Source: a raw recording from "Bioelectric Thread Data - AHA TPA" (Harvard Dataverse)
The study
The authors make bioelectric threads, fibrin threads seeded with human iPSC-derived cardiomyocytes (WTC-GCaMP6f line), meant to carry excitation between pieces of heart tissue. The collection was made to test threads between engineered tissues, under different fabrication conditions, and as sutures in a rat heart.

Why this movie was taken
It is one of repeated trials on a single preparation, so not an independent sample; several share this caption. Two linear engineered heart tissues (upright bars) are bridged by a thread (crossbar), day 2 of coupling. The left tissue is stimulated at 1.5 Hz: 12 pulses, first at 0.29 s, then every 0.667 s; a pulse need not evoke a response. Left panel: raw fluorescence of voltage dye di-4-ANEPPS. Right panel: -dF/F, 0-5%, black-purple-orange-pale yellow; bright means depolarised. There are 409 frames of 20 ms, each averaged from 1 ms frames, covering the whole 8.18 s; finer timing is lost. Change is against a running 2 s resting baseline, lightly smoothed and damped in dim areas. Motion is uncorrected, so edge flicker may be movement, and glow beside tissue scattered light. Use of a contraction blocker is not recorded; pixel size is unknown.

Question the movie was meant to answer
When the left tissue is paced, where and when does electrical activity appear in the two tissues and the thread?

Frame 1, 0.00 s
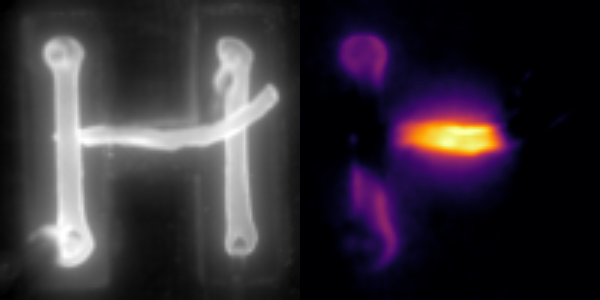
Three pieces of cultured human heart muscle are in contact here: two linear engineered tissues and, bridging them, a fibrin thread seeded with iPSC-derived cardiomyocytes. In working cardiac muscle, sodium and calcium entry depolarises each cell, and current flowing through gap junctions brings its neighbours to threshold, so excitation spreads as a wave. Pacing the left tissue therefore tests two junctions in series, tissue to thread and thread to tissue, after only two days of contact. Touching is not enough; the cardiomyocytes must be electrically joined across each interface.

The thread is already depolarised, although the first pulse is not due until 0.29 s. Its span across the gap gives a strong voltage-dye signal that stops just short of the right tissue, and the free end lying over that tissue is dark. The right tissue appears at rest. The left tissue carries two weak, separate patches of depolarisation, one in its upper end and one in its lower half, with resting muscle around the thread contact between them. Two patches could be successive waves.

This beat was not triggered by the listed pulses. The thread was probably excited by an earlier beat in the left tissue: in unpaced trials of the same preparation, nearly every thread wave follows a left-tissue beat. A spontaneous focus in the thread remains possible. One frame cannot show where it began, and the halo around the thread is scattered light.

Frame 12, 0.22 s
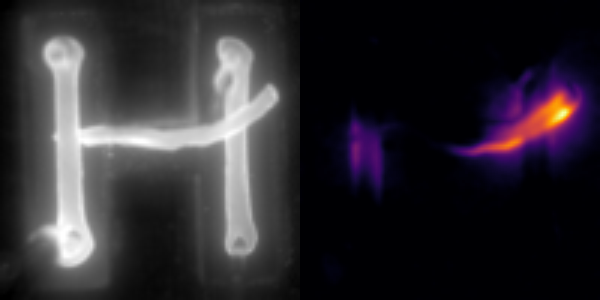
The thread is conducting a slow wave away from the left tissue and out to its free end. The cardiomyocytes in the gap repolarise first on the side near the left tissue, while depolarisation creeps forward, crosses over the right tissue by about 0.12 to 0.14 s and reaches the tip by about 0.2 s. The end that was dark earlier was therefore excitable and simply had not yet been reached. Taking most of 0.2 s to cover roughly the last third of the thread is slow, probably because young cells are sparsely or poorly joined by gap junctions.

The direction fits excitation entering from the left tissue, but a spontaneous focus at that end of the thread would look the same. The right tissue still shows only faint glow beside the thread, although the wave has already passed over it, so it has not yet been captured.

The left tissue is conducting a wave of its own. The patch in its upper end fades, while the one in its lower half climbs, recovering behind itself, and reaches the thread contact by about 0.2 s without exciting the thread there so far. Muscle at the edges and centre depolarises together as it passes, which fits a voltage wave better than contraction. The first pulse is still to come, so this wave began before it.

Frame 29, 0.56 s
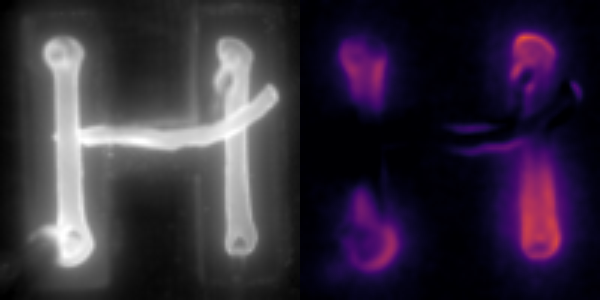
The thread's wave has now excited the right tissue, after a delay at the crossing. The tissue's cardiomyocytes depolarise first beside the thread, at about 0.25 s, just as the thread's tip has fired. Two fronts then run outward, reaching the nearer end by about 0.40 s and the far end by about 0.50 s. Scattered light from the thread could not travel like this. A chance focus exactly at the crossing is possible but less likely. The delay probably reflects a small, poorly coupled patch of thread cells slowly charging a much larger muscle.

The 0.29 s pulse cannot be the cause, because the right tissue began to fire before it. By 0.56 s the right tissue is repolarising from the crossing outward, in its order of activation.

In the left tissue, the wave that was at the contact moves on into the upper end, and the muscle at the contact recovers. A new patch of depolarisation meanwhile begins at the lower end by about 0.4 s and grows there, probably the response to the 0.29 s pulse. The thread beside the left tissue stays at rest although a wave has just passed it.

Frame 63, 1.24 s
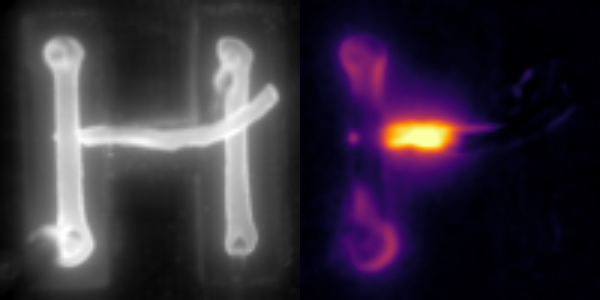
The left tissue is conducting slow waves from one end to the other, and one of them has probably just entered the thread. The depolarised band that began at its lower end after the 0.29 s pulse reaches the thread junction by about 0.85 s, lies across it until about 1.0 s, and continues to the upper end by 1.24 s. Meanwhile a new band starts at the lower end by 1.12 s, after the 0.957 s pulse. Each pulse therefore seems to launch one wave, which needs almost 0.6 s from the pulse to reach the thread.

The thread's cardiomyocytes fire beside the left tissue at about 1.07 s, roughly 0.2 s after that band's front reached the junction, and their own front covers about half the gap by 1.24 s. This order strengthens the case for tissue-to-thread coupling, though a spontaneous focus there remains possible. So long a lag at one contact suggests that current passes weakly and charges the thread's cells slowly.

The right tissue repolarised outward, with its ends last, and now rests, not yet reached.

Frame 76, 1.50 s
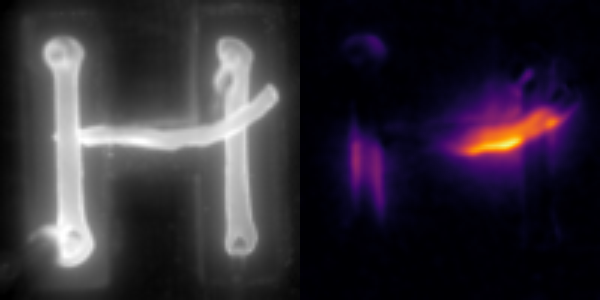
The thread is carrying its second wave toward the right tissue, and its cardiomyocytes recover in the order they fired. The front moves from mid-gap at 1.24 s to the right tissue's edge at about 1.36 to 1.42 s and lies across that tissue by 1.50 s, while repolarisation follows from the left. Cells at mid-gap stay depolarised for only about 0.25 s. The front slows somewhat near the right tissue, possibly because resting muscle there drains current from the thread.

The right tissue has not clearly fired: only faint signal lies beside the crossing, which scatter or movement could explain. After the first wave it also lagged the thread, so capture could still follow.

In the left tissue, the newer band leaves the lower end and is just reaching the thread junction by 1.50 s, about 0.67 s after its predecessor, whose signal fades at the upper end. That interval is the pacing interval, so the tissue appears to follow the pulses one for one despite its slow conduction. The thread beside that junction has recovered but not yet refired.

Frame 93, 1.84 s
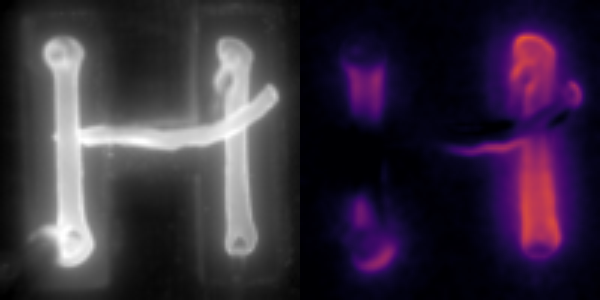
The thread has captured the right tissue a second time, strengthening the case for thread-to-tissue coupling. The thread's wave reaches its free end by about 1.62 s, as tissue cardiomyocytes beside the crossing begin to depolarise. Fronts then run both ways, reaching the nearer end by about 1.78 s and the far end by 1.84 s. Capture again lags the thread's arrival, repeating the first beat's delay and making a chance focus less likely. The thread repolarises toward its tip; the thin strip left along its edge in the gap, paired with a dark side, is probably movement.

In the left tissue, the band passes the junction toward the upper end, but the thread does not refire. Its cells there fired roughly 0.4 s earlier, so they were probably still refractory, or the weak junction supplied too little current. The right tissue's captures are about 1.34 s apart, two pacing intervals, hinting at 2:1 transmission. A new band at the lower end by 1.72 s follows the 1.623 s pulse, supporting capture of the left tissue.

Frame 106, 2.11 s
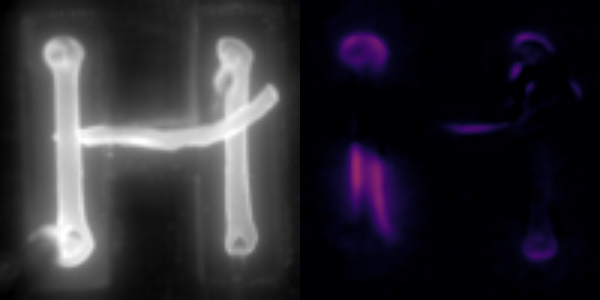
The right tissue is recovering from its second captured beat in the order it fired. Cardiomyocytes beside the thread crossing repolarise by about 1.92 to 1.96 s, roughly 0.3 s after activation. Recovery then moves toward both ends, leaving only faint signal there by 2.11 s. As potassium currents outweigh the fading calcium current, the cells become excitable again.

The thread's remaining signal is probably mechanical: the strip on one edge fades while one grows on the opposite edge, as if the thread shifts sideways and then swings back. A travelling action potential would not swap edges, so some contraction probably persists.

In the left tissue, the older wave reaches the upper end by about 1.96 s and fades, without having excited the thread. Its successor climbs from the lower end, which recovers behind it, and by 2.11 s lies just below the thread junction. The thread there last fired about 1 s ago. In unpaced trials of the same preparation, left-tissue beats about 1 s apart both entered the thread, so this wave should find it excitable. Firing next would support 2:1 transmission.

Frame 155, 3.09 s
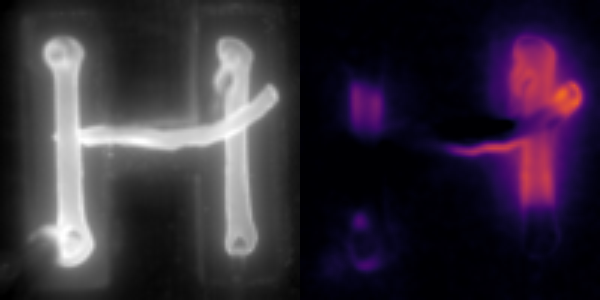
The thread has fired exactly when 2:1 transmission predicted. Its wave starts as a small depolarised spot where it touches the left tissue at 2.43 s, after that tissue's band has arrived there. That pins the origin to the contact and strengthens the case for tissue-to-thread coupling; the lag suggests weak junctions charging the thread slowly. The wave reaches the right tissue's edge by about 2.77 s and the tip by 2.93 s, when cardiomyocytes beside the crossing begin to depolarise.

The right tissue is now captured a third time, again about 1.3 s after the last. Its fronts have filled the shorter arm but not yet the far end.

The left tissue repeats its pattern every 0.66 s, matching 1:1 capture by the pulses. By 3.09 s its next band sits where its predecessor did at 2.43 s, yet the thread has not refired, so every second wave probably fails at this contact. Refractoriness and insufficient current remain possible causes. The strip along the thread's edge, paired with a dark side, is again probably contraction.

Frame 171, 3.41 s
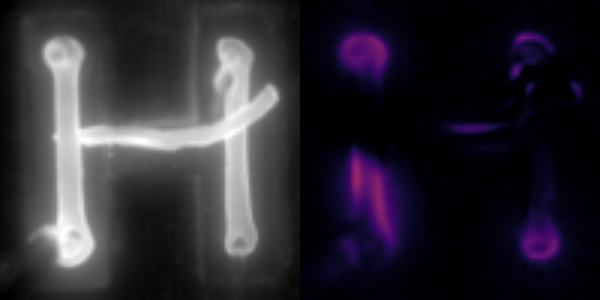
The right tissue completes its third captured beat, then recovers in the order it fired. Excitation finishes spreading into the end farther from the thread by about 3.19 to 3.25 s. Cardiomyocytes beside the crossing have meanwhile begun to repolarise, and are largely recovered by 3.31 s, leaving signal mainly at the two ends by 3.41 s. That is again roughly 0.3 s of depolarisation at the crossing, so this two-way response is reproducible.

The thread's tip repolarises by about 3.25 s. Its edge strips swap sides as before, and small bright crescents with dark neighbours persist at its tip and in the tissue's notch, so contraction probably outlasts the electrical wave there.

In the left tissue, the older band reaches the upper end and fades. Its successor, following the 2.957 s pulse, climbs from the lower end to just below the thread junction. The thread's left end remains at rest. If 2:1 transmission and its earlier lag hold, this band should excite the thread near 3.75 s.

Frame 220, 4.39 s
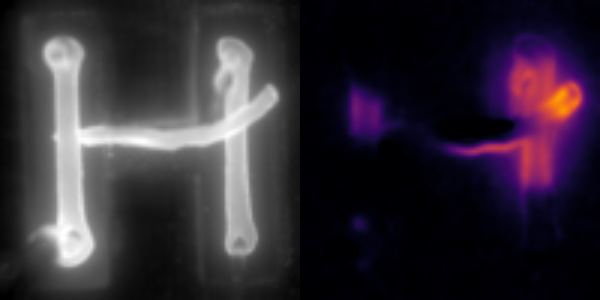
The thread has kept the predicted schedule: it skipped the intervening left-tissue band, then fired on the next, making a fourth capture of the right tissue. Depolarisation at the contact is barely beginning at 3.73 s, with that band at the junction. By 3.89 s the thread's cardiomyocytes are active beside the left tissue. The front reaches the right tissue's edge by about 4.07 s and the tip by 4.23 s, with cells behind recovering. Tissue beside the crossing then depolarises, and by 4.39 s two fronts occupy most of the shorter arm and part of the longer one.

The left tissue's next band is again at the contact, without the thread refiring. It arrived there at about 4.2 s, some 0.45 s after the thread fired and 0.2 s after the thread's membrane signal had recovered. The block therefore probably reflects weak junctional current, excitability that lags repolarisation, or both. Rate matters in this preparation: in unpaced trials the contact passed beats 1 s or more apart, with a lag of about 0.06 s after long rests and 0.14 s after 1 s.

The strip that persisted on the resting thread's edge switches sides after the wave, supporting contraction rather than voltage.

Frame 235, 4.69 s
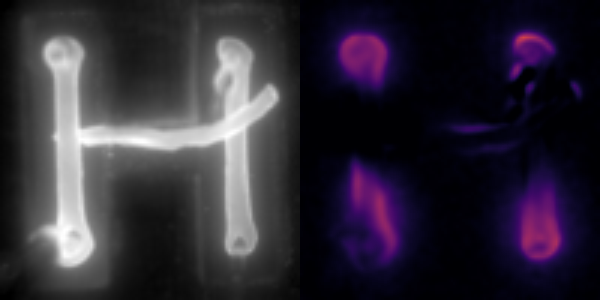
The right tissue completes its fourth captured beat and then recovers outward from the crossing, as in earlier beats. Its shorter arm fills by about 4.45 s, and the front in the longer arm advances steadily to the end by about 4.53 to 4.59 s. Cardiomyocytes beside the crossing are already repolarising then, leaving signal mainly at both ends by 4.69 s.

In the left tissue, the older band moves from the contact to the upper end, while its successor, following the 4.29 s pulse, climbs from the lower end to just below the contact. The thread's left end stays at rest well past its usual lag, so the older band was truly blocked rather than delayed. The approaching band should therefore fire the thread near 5.05 to 5.1 s.

The left tissue's signal is weaker than the right's. Responding twice as often, its cells may recover less fully between beats, though dye loading or the running baseline could also contribute. The thread's edge strips are swapping sides again.

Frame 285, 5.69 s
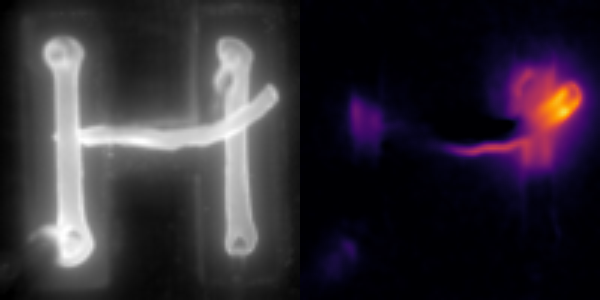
The thread has fired on the predicted beat, carrying a fifth captured beat into the right tissue and upholding 2:1 transmission. At 5.03 s the left tissue's band is at the contact and the thread is still at rest. By 5.19 s the thread's cardiomyocytes beside the contact are strongly depolarised, and the wave fills most of the gap by 5.35 s. By 5.53 s it is crossing the right tissue while cells nearer the contact recover, and by 5.69 s it is at the tip. Tissue cardiomyocytes on both sides of the crossing have then begun to depolarise.

A small spot on the opposite side of the left tissue lights up with the thread at 5.19 s. It is probably a stub of the thread passing through or around the muscle, joined to the same source, although movement could contribute.

The left tissue's next band, probably from the 4.957 s pulse, is at the contact by 5.69 s. It should be blocked, leaving the thread to refire near 6.4 s.

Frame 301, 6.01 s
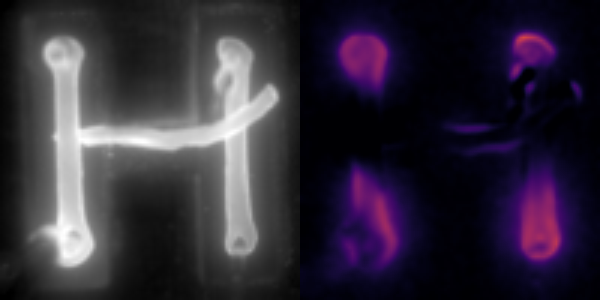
The right tissue completes its fifth captured beat, conducting faster than the left tissue that supplies it. Its front fills the shorter arm by about 5.79 s and reaches the end of the longer arm by about 5.91 s, while cardiomyocytes at the crossing are already repolarising. By 6.01 s only the two ends remain depolarised, as in earlier beats.

In the left tissue, the band takes almost 0.4 s from the contact to the upper end. The right tissue's front covers a slightly longer path in about 0.25 s, so it travels nearly twice as fast. Resting twice as long between beats may let the right tissue's sodium channels recover more fully. Rate is probably the larger part of the difference: in unpaced trials the left tissue conducts about one and a half times faster than here and approaches the right tissue's speed, so alignment or gap-junction coupling need explain only the remainder.

The thread's left end stays at rest, so that band was blocked as predicted. The band launched after the 5.624 s pulse is climbing toward the contact and should fire the thread near 6.4 s. The thread's edge strips are again swapping sides, probably through contraction.

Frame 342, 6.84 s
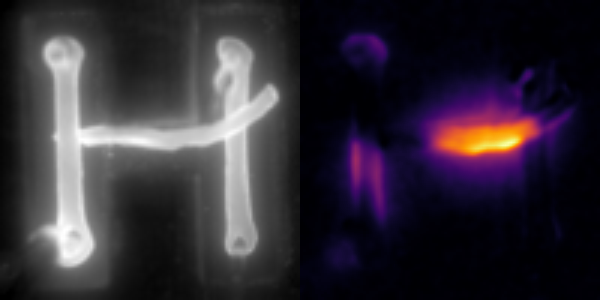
The thread has fired on the left-tissue band that 2:1 transmission predicted. Its lag is clear: by 6.42 s the band's tail is passing the contact, yet the thread is still at rest. By 6.56 s its first third is strongly depolarised while the neighbouring muscle looks recovered. Weak junctions probably bring the thread's cells to threshold only late in the tissue's action potential, which would leave little safety margin and make failure on alternate beats unsurprising. The stub across the left tissue fires with the thread again, not with the passing band, supporting electrical continuity with the thread.

The front crosses about three-quarters of the gap by 6.70 s and overlies the right tissue by 6.84 s. Cells near the contact have recovered by then, after no more than about 0.4 s.

The right tissue has rested since its fifth beat; paired bright and dark features around its notch are probably movement. The next left-tissue band is reaching the contact and should be blocked, while a sixth capture should begin near 6.9 s.

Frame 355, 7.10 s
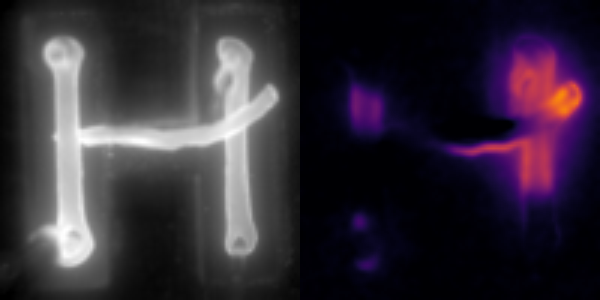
The thread has captured the right tissue a sixth time, and its last segment fires before the tissue responds. The front already overlies the tissue's near side at 6.84 s and reaches the thread tip by about 6.96 s. Tissue cardiomyocytes on both sides of the crossing depolarise only at about 6.98 to 7.02 s, slightly later than the 6.9 s I predicted; the interval since the last capture is about 1.35 s. Probably much of the overlapping thread must be depolarised together to supply enough current for the larger muscle.

Once triggered, the tissue conducts quickly: within about 0.1 s its fronts nearly fill the shorter arm and reach about halfway along the longer one. The thread recovers behind the front, leaving a stationary edge strip paired with a dark side, probably contraction.

The left tissue's band is passing the contact while the lower end activates again after the 6.957 s pulse. The thread there is at rest, but its usual lag of about 0.2 s has only just elapsed, so block is not yet proven.

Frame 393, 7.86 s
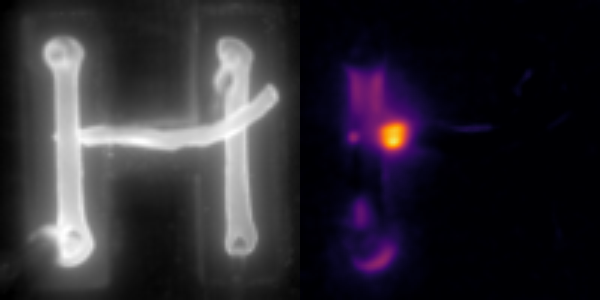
The thread has fired again on the alternate beat, starting its seventh wave and confirming the block left open at 7.10 s. That band reached the left tissue's upper end by 7.36 s and was fading at 7.48 s, without exciting the thread. Its successor was at the contact by 7.60 s and mostly past it by 7.74 s, with the thread still at rest. By 7.86 s the thread's cardiomyocytes there are strongly depolarised in one compact patch, while neighbouring muscle below is dark.

Such a late start fits weak junctions that bring thread cells to threshold slowly. Excitation could instead be delayed along a thread segment inside the tissue, but the stub opposite lights up slightly after the thread at the gap, not before it, so excitation does not appear to enter from that side.

The right tissue filled its longer arm by about 7.22 s, then recovered outward and is at rest by 7.60 s. At the thread's usual pace, a seventh capture would come near 8.35 s, after the recording ends. The left tissue's lower end, meanwhile, has answered the 7.624 s pulse.

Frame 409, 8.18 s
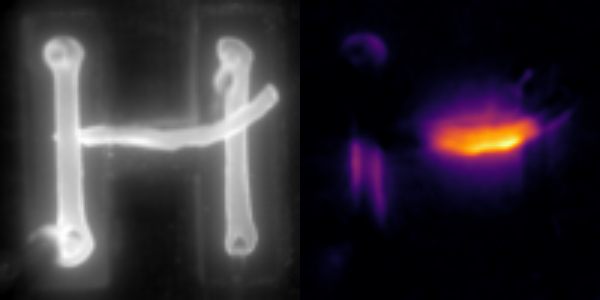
The thread is carrying its seventh wave to the right tissue, but the recording ends before that tissue answers. From its compact start at 7.86 s the front passes mid-gap by about 8.00 s, reaches the right tissue's edge by about 8.12 s and is part-way across by 8.18 s, slowing somewhat, as on the second wave. Cells at the contact recover by about 8.08 s, roughly 0.2 s after firing, and the stub recovers with them. Only scatter and probable movement show around the resting right tissue.

In the left tissue, the older band fades at the upper end while its successor reaches the contact; whether it would be blocked is not recorded.

The six captures lie 1.33 to 1.35 s apart, including the first. That first thread wave therefore belonged to the same 2:1 rhythm, probably from pacing already under way. The lag at the tissue-to-thread contact has crept from about 0.22 to 0.25 s over the recording, as it also did in two repeat trials, so transmission there weakened slightly; accumulating fatigue or light exposure of the dye-loaded cells could be why. In this trial the coupling works, but only on alternate left-tissue beats, with failure at the tissue-to-thread contact.

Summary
Excitation passes through two cell contacts in series: paced left tissue to thread, then thread to right tissue. Cardiomyocytes within each piece relay depolarisation to their neighbours, presumably through gap junctions.

The left tissue answers every 0.67 s with a weak wave that starts at its lower end after each pulse and reaches the thread contact almost 0.6 s after that pulse. The thread fires on alternate waves, about 0.22 to 0.25 s after the wave reaches the contact. Its first wave was already under way at 0.00 s; later ones start near 1.07, 2.41, 3.76, 5.11, 6.45 and 7.80 s, each crossing in roughly 0.5 s while cells behind recover.

The first six thread waves excite the right tissue beside the crossing, near 0.25, 1.58, 2.94, 4.28, 5.63 and 6.98 s. Two fronts then run to its ends, and recovery follows the same order. The seventh wave is still crossing when the recording ends. Edge strips that swap sides suggest some contraction persists.

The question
Clearly for where and when, less so for why. Activity appears in the left tissue at the paced rhythm, in the thread on every second left wave, and in the right tissue about 0.2 s after each thread wave reaches that tissue's near edge. The right tissue therefore beats at about 0.75 Hz. Compare 3.73 s, when a left wave is at the contact and the thread begins to fire, with 3.09 and 4.39 s, when the left wave is in much the same place and the thread does not.

Thread-to-tissue transmission is well supported. So is tissue-to-thread transmission: two repeat trials show the same 2:1 pattern at the same phase to the pulses, and in two unpaced trials the preparation beats irregularly, 1 to 3.8 s apart, with nearly every thread wave following a left-tissue beat. A thread pacemaker running by chance at this rate is therefore unlikely. One unpaced beat ran from right to left, so both contacts can also conduct backward. The left signal is weak, but edges and centre of the muscle depolarise alike, so it is mainly voltage.

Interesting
1. The first contact passes alternate beats, whereas the second passed all six that could be followed. The lag at the first contact depends on rate: about 0.06 s after long rests and 0.14 s after about 1 s in unpaced trials, and over 0.22 s here. That suggests weak current, slow recovery of excitability, or both. The second contact was tested here at only half the rate. The pattern is fairly certain, its cause is not. Pace at several rates between 1 and 1.5 Hz, pace the right tissue equally fast, and stain connexin 43 at both contacts.

2. The thread's end depolarises almost fully before the right tissue fires. A long overlap may be needed to charge the larger muscle, or only the distal part may be coupled. The delay is reproducible and similar in unpaced beats; the explanation is a guess. Image the crossing at 1 ms resolution and vary the overlap length.

3. The right tissue conducts nearly twice as fast, spanning its longer arm in about 0.25 s, while the left takes about 0.5 s over a similar distance. Rate probably explains most of this, because unpaced the left tissue conducts about one and a half times faster than here and the right tissue no faster. Better alignment could explain the rest. Pace each tissue at matched rates with contraction blocked, then compare alignment.

